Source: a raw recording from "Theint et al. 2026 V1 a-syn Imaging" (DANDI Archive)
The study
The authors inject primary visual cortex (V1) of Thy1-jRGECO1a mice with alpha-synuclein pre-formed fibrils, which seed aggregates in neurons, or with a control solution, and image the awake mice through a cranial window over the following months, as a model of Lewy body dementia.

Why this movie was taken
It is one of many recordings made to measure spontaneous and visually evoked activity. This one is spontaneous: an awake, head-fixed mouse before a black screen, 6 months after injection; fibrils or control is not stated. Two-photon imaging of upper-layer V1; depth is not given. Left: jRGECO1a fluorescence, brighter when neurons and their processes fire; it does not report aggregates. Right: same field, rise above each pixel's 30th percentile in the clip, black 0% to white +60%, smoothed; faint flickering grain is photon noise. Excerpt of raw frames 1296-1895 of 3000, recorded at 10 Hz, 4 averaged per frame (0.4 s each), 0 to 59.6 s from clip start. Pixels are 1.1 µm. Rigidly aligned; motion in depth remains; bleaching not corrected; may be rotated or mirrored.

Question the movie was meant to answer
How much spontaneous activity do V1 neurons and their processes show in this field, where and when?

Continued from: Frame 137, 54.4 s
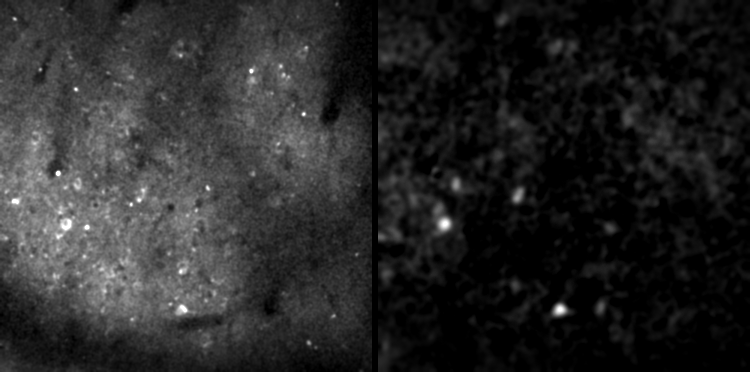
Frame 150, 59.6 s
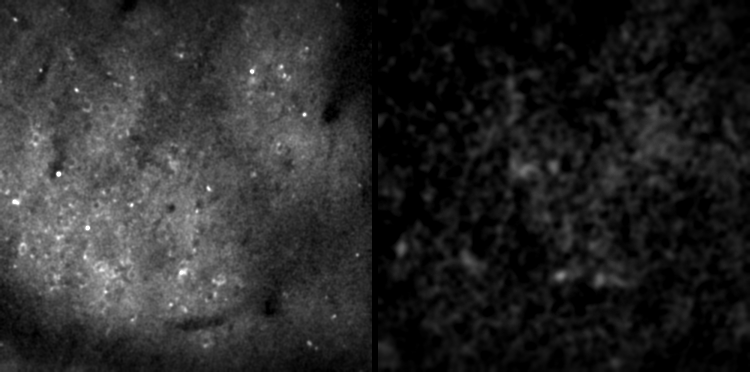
The two neurons that were strongest at 54.4 s wind down, one of them after firing again. The side-cluster ring dims at 55.2 s, is still raised at 56.0 s and is gone by 56.8 s. It fades through mesh that first darkens and then recovers, and its course of well over a second is long for clearance alone, so firing probably tailed off. The soma at the vessel's end dips at 55.2 s, peaks again at 55.6 to 56.0 s, is faint at 56.8 s and gone by 58.0 s, which suggests a second burst.

A neighbour above the ring strengthens at 55.2 s, nearly vanishes, then returns at 56.8 s, when a compact soma below flashes strongly. By 58.0 s no cell is strongly raised. Neuropil rises at 57.6 s, is almost silent at 58.4 s and rises again at 58.8 to 59.2 s, when one mid-field cell flashes. Only faint sites remain at 59.6 s; several crisp ring-shaped somata show little rise, so sharp outlines do not imply firing.

Across the clip, firing of single cells stays sparse, but more cells tend to fire when the neuropil is raised, so activity is partly shared. Outlines and steady puncta hardly change with the neuropil swings, which are therefore probably mostly neural. Nothing here reveals a fibril effect.

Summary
Thy1-labelled, probably pyramidal, neurons in V1 fire sparsely within a dense mesh of dendrites and axons whose activity swings up and down together. Each burst admits calcium, brightens jRGECO1a, then fades, often within one 0.4 s sample; in other Thy1-jRGECO1a mice the signal halves in 110-180 ms (PMC6181368), so longer events imply continued spiking. A round cell peaks at 7.2 s and a crescent-shaped soma at 13.2 s. The soma at the elongated vessel's end is bright at 28.4 s and still raised at 29.6 s. The strongest burst saturates a soma above that vessel at 38.0 s while the mesh dims; another neuron above the vessel peaks at 45.2 s. The vessel-end soma and a side-cluster ring are strongest at 54.4 s, and both have faded by 58.0 s.

The neuropil is most active at 10.0-10.4, 36.4-37.6, 42.8-43.6 and 46.4 s, 5 to 9% above its usual brightness, and nearly silent at 5.6, 17.2, 27.6, 31.2 and 50.8 s. Between dim and bright moments the mesh changes by about 9%, but the local contrast of steady puncta by under 2%, and outlines match closely, so these swings are probably mostly shared synaptic and axonal activity rather than movement in depth.

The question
The movie answers it for this field. A conservative count finds about 280 local events at about 135 sites, some probably processes or several readings of one cell; roughly 77 sites are active more than once. On average 2.5 sites are active per sample, with a maximum of ten at 46.4 s. Most events last one sample. They are scattered but recur in the lower field, near the elongated vessel and in the side cluster. Short segments, as at 10.8-11.6 s, suggest dendritic events but are few.

Firing is staggered yet not independent of the mesh: active sites average 1.1 when neuropil is in its dimmest third and 3.6 in its brightest. Neuropil coherence over such distances is known in mouse V1 (PMC5519560). At 42.4 s the rise starts on one side before filling the field. Each baseline comes from the same clip, so sustained activity would be hidden; treatment is unstated, so no fibril effect can be judged.

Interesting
1. Bright puncta hold their places from 0.0 to 59.6 s with little matching rise, although the very brightest saturate the display. They may be lysosomes holding sensor, as jRGECO1a puncta are in other mice (PMC4846379), or lipofuscin; a link to synuclein handling is speculation. I am confident they are steady, not what they are. Test: image at a wavelength that excites jRGECO1a poorly, then stain for LAMP1 and phosphorylated synuclein.

2. The vessel-end soma bursts again and again, about a dozen times from 14.8 to 56.0 s, in quiet and active mesh alike, and looks filled while many neighbours are rings. It could be an unusually active or hyperexcitable cell, or simply cut off-centre; other cells also look filled at their brightest, so filling alone does not show stress. Confidence is high for repeated activity, low for its cause. Test: a z-stack, faster imaging and targeted spike recording.

3. The neuropil falls silent for a fraction of a second to a few seconds, sometimes in one step (17.2, 46.8 s) and once over two seconds (25.6-27.6 s), while some cells fire on. Such lulls may follow arousal or slow cortical rhythms; that is a guess. Small movements cannot be excluded. Test: record running, pupil and local field potential alongside a calcium-insensitive marker.

